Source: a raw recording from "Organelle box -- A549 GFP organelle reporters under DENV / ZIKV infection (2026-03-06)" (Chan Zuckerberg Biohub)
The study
Live human lung adenocarcinoma A549 cells, each well carrying one GFP-tagged organelle marker, were imaged in 3D every 6 h on a spinning-disk confocal in two uninfected wells, a Dengue virus well and a Zika virus well. For this marker the archive holds 8 Zika fields (D1), 9 Dengue fields (C1) and 18 uninfected fields (A1, B1).

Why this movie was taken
It is one Zika field (well D1) of that collection, not chosen for what it shows and possibly uneventful. Left: GFP-tagged MAP4, a microtubule marker, as a maximum projection that may not span the full cell depth (gamma 0.7; brightest parts can saturate). Right: label-free phase, one plane. There are only 4 frames, at 0, 6, 12 and 18 h after the first; filming began a few hours after virus was added, exact delay and dose not given. Scale 0.353 µm per pixel. No channel reports which cells are infected. Cells may move, divide or detach unseen between frames. Bleaching, drift and focus are uncorrected. Fields of one well may overlap and are not independent replicates.

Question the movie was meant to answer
Do the MAP4-GFP pattern, cell shape or cell number change over 18 h in the Zika virus well, and does any change differ from uninfected or Dengue wells?

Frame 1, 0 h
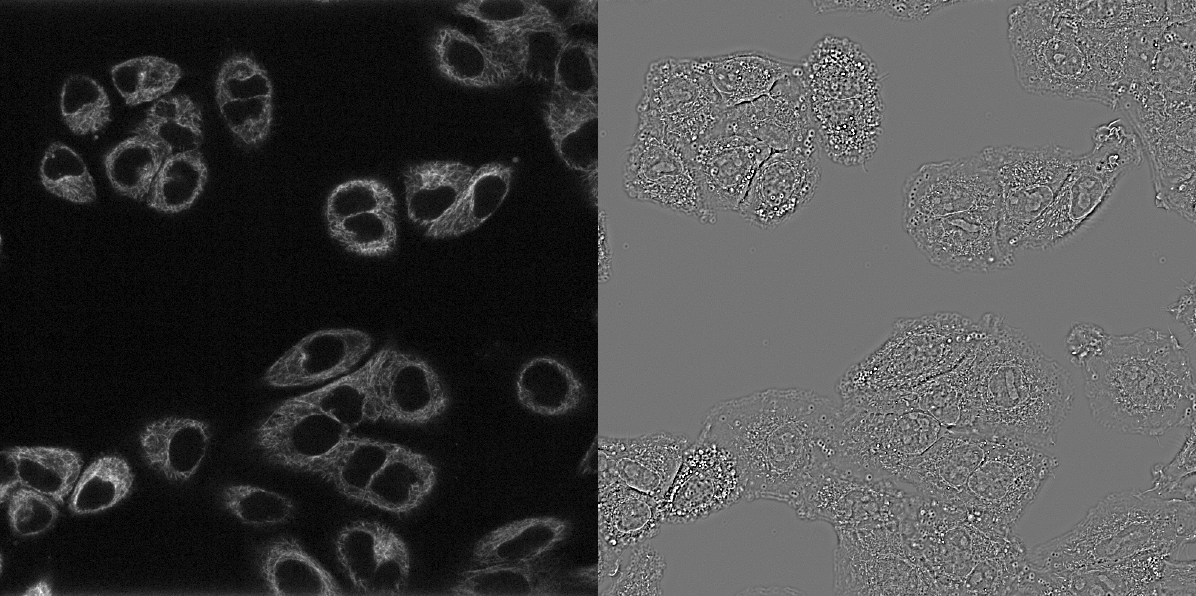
These A549 lung epithelial cells are in interphase, spread in cohesive islands with bare substrate between them, and their microtubule networks look intact. MAP4 binds along the microtubule lattice and helps stabilise it, so MAP4-GFP reports the tracks that kinesin and dynein use to position ER, Golgi and endosomes. Fine filaments wrap each nucleus, which excludes the marker, and fan toward the cell edge. Phase shows the cells reaching well beyond the MAP4 signal, probably because the projection misses the thin, basal margins. Several outlines hold two nuclear voids separated by a MAP4-lined strip; these are binucleate cells or tightly apposed neighbours, and MAP4 alone cannot tell which. In a few cells, MAP4 brightens in a patch indenting the nucleus, probably around the centrosome. No spindle is evident.

Zika replicates on ER membranes. In earlier work its replication sites gather beside the nucleus, and in A549 cells a microtubule cage can enclose both them and the nucleus by about 24 h [PMC13288479]. The experiment asks whether such remodelling, rounding or cell loss appears here. The juxtanuclear patches cannot be read as infection, since uninfected cells also focus microtubules there and nothing marks infected cells. Granule-rich cells and a small crumpled, MAP4-poor body at the tip of one spread cell's process show that the population already varies. This frame is therefore an early post-exposure reference, not a pre-infection baseline.

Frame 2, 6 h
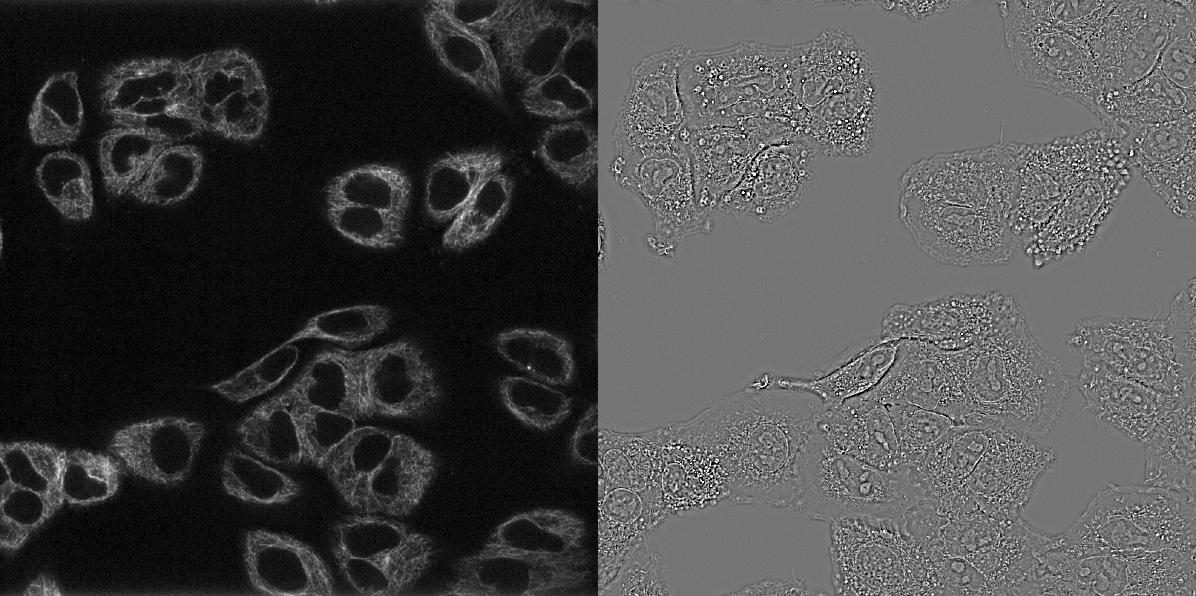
The cells keep moving and probably dividing, with filamentous MAP4 networks still surrounding their nuclei. In the central island, two slender cells joined end to end by a thin MAP4-positive process now lie where one spindle-shaped cell lay. They are probably its daughters migrating apart, though no mitosis was caught and a neighbour could have moved in. Similarly, two cells with facing, elongated nuclei lie side by side where one spread cell with a single round nucleus had been. Division is the likeliest source, because the crumpled body seen beside that cell had no MAP4 network or visible nucleus with which to re-spread as a second cell. The compact bright MAP4 spot at their interface is probably a midbody remnant, since MAP4 also marks the bridges between daughters in uninfected wells, but a centrosome remains possible.

The isolated two-nucleus outline persists, but phase now shows a dark line running between its nuclei. That favours two tightly apposed cells over one binucleate cell. Some upper-island nuclei are now lobed or crossed by MAP4 strands. The pair next to the two-nucleus outline has become granular with a beaded edge, perhaps from stress or retraction. No consistent perinuclear cage or widespread rounding is evident, so nothing here is specific to Zika.

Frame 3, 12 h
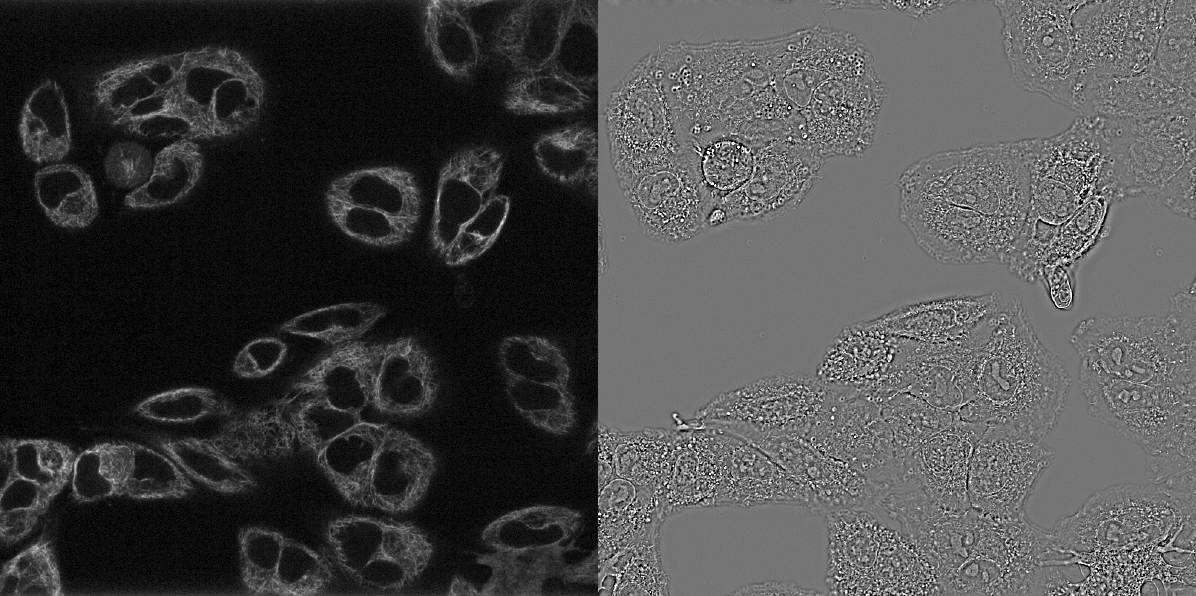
One upper-island cell is in mitosis, while most others keep filamentous interphase MAP4 networks. The lower pair has one member rounded into a sphere about 18 µm across. Inside it the nuclear void and interphase network are gone, MAP4-GFP is dim and diffuse in the cytoplasm, and a fan of brighter fibres fills the centre. That is a spindle: the interphase array disassembles at mitotic entry and tubulin reassembles into spindle microtubules that MAP4 still decorates. Dividing uninfected cells look similar, with a brighter spindle. The two poles cannot be resolved here, so the stage is uncertain.

The two slender cells have lost their MAP4-positive link, and one has shortened into an ovoid. That fits separating daughters, but also a retracting process. Beside them, elongated cells and a nucleus-free microtubule mesh, probably a flat part of a cell, now fill former gaps.

The granular pair is changing differently. One cell has narrowed inside a thick, smooth MAP4 rim, with a small, nearly MAP4-negative body at its tip, possibly a shed fragment or another cell. Its partner has a smooth, phase-clear space below the nucleus, which also excludes MAP4; it is probably a vacuole or a gap between overlapping cells. Near the lower-right edge a cell with diffuse MAP4 has drawn in, leaving thick branched processes. Nuclear indentation remains patchy, without a common cage or widespread loss.

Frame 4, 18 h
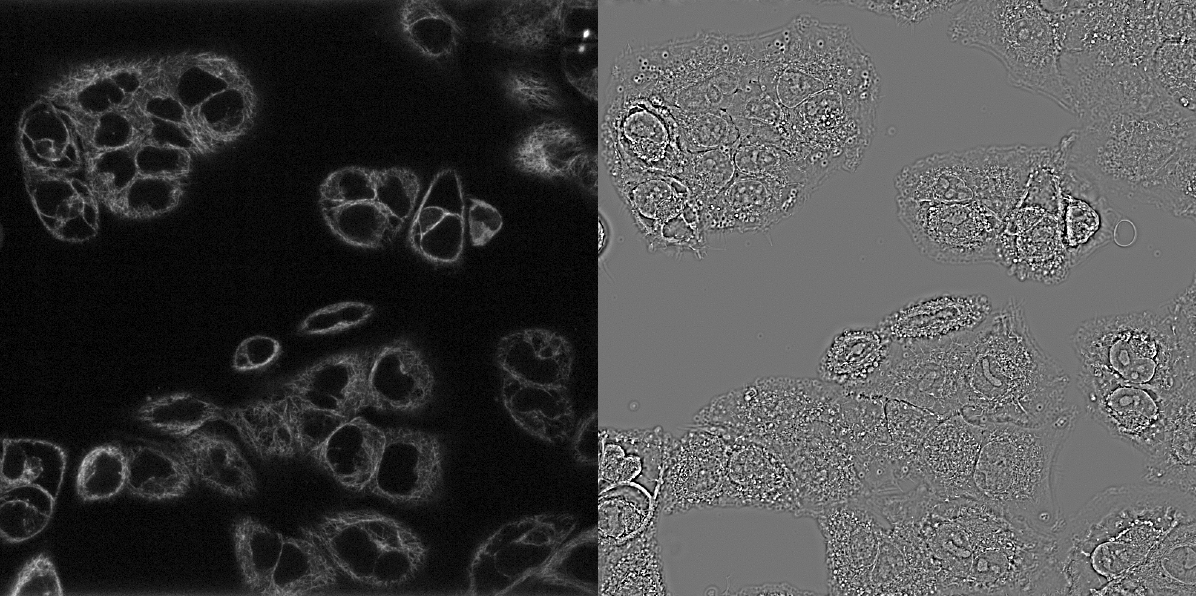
A subset of cells is partitioning its cytoplasm: MAP4 is pushed into smooth rims and thin strands around large spaces, while many neighbours keep open filamentous networks. In the outer two cells of the upper island and in a pair at the lower-left edge, phase shows the nucleus in its own outline, a granular zone against it with a small MAP4 tuft, and smooth, marker-free spaces beyond. These voids are therefore not simply lobed nuclei. Large vacuoles are likeliest, though gaps between overlapping cells are possible. The granular pair has drawn into one smooth MAP4 rim around three compartments, with a compact cell of partly diffuse MAP4-GFP beside it. In the right-hand pair, a sharp phase outline encloses each nucleus and its granular zone while MAP4 stays largely filamentous.

Zika can gather the ER into a compartment that dents the nucleus into a bean shape [PMC8699624] and can cause ER-derived vacuoles [PMC6971992]. In A549 cells a microtubule cage can enclose nucleus and replication sites [PMC13288479]. The pattern fits these effects, but no marker here reports virus or ER, so stress or thickening remains possible.

The mitotic sphere is gone, and the place of the lower pair now holds at least three nuclei with visible nucleoli, so the division probably completed unseen. The isolated two-nucleus outline now has three voids separated by MAP4 strips, consistent with apposed cells, one perhaps having divided. Widespread detachment is not evident.

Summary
MAP4 decorates and stabilises microtubules, the tracks that organelle motors follow, so MAP4-GFP reports network shape around nuclei that exclude it. At 0 h, these A549 cells spread in islands with fine filaments fanning from the nuclear region. By 6 h they had rearranged and probably divided: in two places, two cells lay where one had been, one couple joined by a MAP4-positive process and the other with a bright, midbody-like spot between them. At 12 h one upper-island cell was a sphere holding spindle fibres, and a granular pair was narrowing inside smooth MAP4 rims. By 18 h the sphere had been replaced by spread cells with extra nuclei, so division probably completed. Meanwhile a subset, including the granular pair, the outer cells of the upper island and a lower-left pair, had MAP4 pushed to rims and strands around large spaces, with the nucleus and a granular zone set apart from them in several cells. Many neighbours kept open filamentous networks.

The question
MAP4 pattern and shape change in a subset, first clearly in the granular pair at 12 h and in several cells at 18 h. No cage common to all cells, widespread rounding or mass detachment appears. Cell number probably does not fall and may rise: mitosis is seen, and cell cover grows from roughly 56 to 65% of the field, although spreading contributes and cells cross the field edge.

Against wells compared by eye and unblinded, two other Zika fields show the same rims, compartmented cells and phase-clear spaces at 18 h. Two uninfected fields, one per well, show cells dividing and filling gaps but no clear equivalent at 18 h; one held a bright cell with ringed nuclei at 6 h, so a smooth MAP4 rim alone is not specific. One Dengue field mostly keeps open networks, but has one cell with a sharply outlined nucleus and granular zone beside a smooth space, and one foamy cell. Strong phase edges within cells rose from 0 to 18 h in all three Zika fields and the Dengue field, but not in the uninfected two. This suggests a change enriched in the Zika well and weaker in the Dengue field, but with one well per virus, few fields and no infection marker it cannot be attributed to infection.

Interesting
1. In altered cells at 18 h, the nucleus and a granular juxtanuclear zone sit apart from smooth, MAP4-free spaces. The zone could be a replication compartment, which in Zika-infected A549 cells gathers at the centrosome and can be enclosed with the nucleus by a microtubule cage [PMC13288479], and the spaces ER-derived vacuoles [PMC6971992]. The arrangement is clear, its identity uncertain. Full-depth imaging with ER, DNA and double-stranded RNA labels, scored blind across all wells, would test it.

2. Altered cells often sit side by side, as in the upper island and the lower-left pair. This could reflect shared lineage, local crowding or local viral spread. Confidence is low with so few cells. Frequent imaging with a live infection reporter, plus spatial statistics over many fields, would test it.

3. In the right-hand pair at 18 h, a sharp phase outline encloses each nucleus and its granular zone while MAP4 stays largely filamentous. This may be an earlier stage than the rimmed cells, with perinuclear change preceding microtubule displacement, or the cells may simply have thickened or shifted in focus. Confidence is low to moderate. Phase z-stacks with nuclear-envelope and MAP4 markers every few minutes would establish the order.

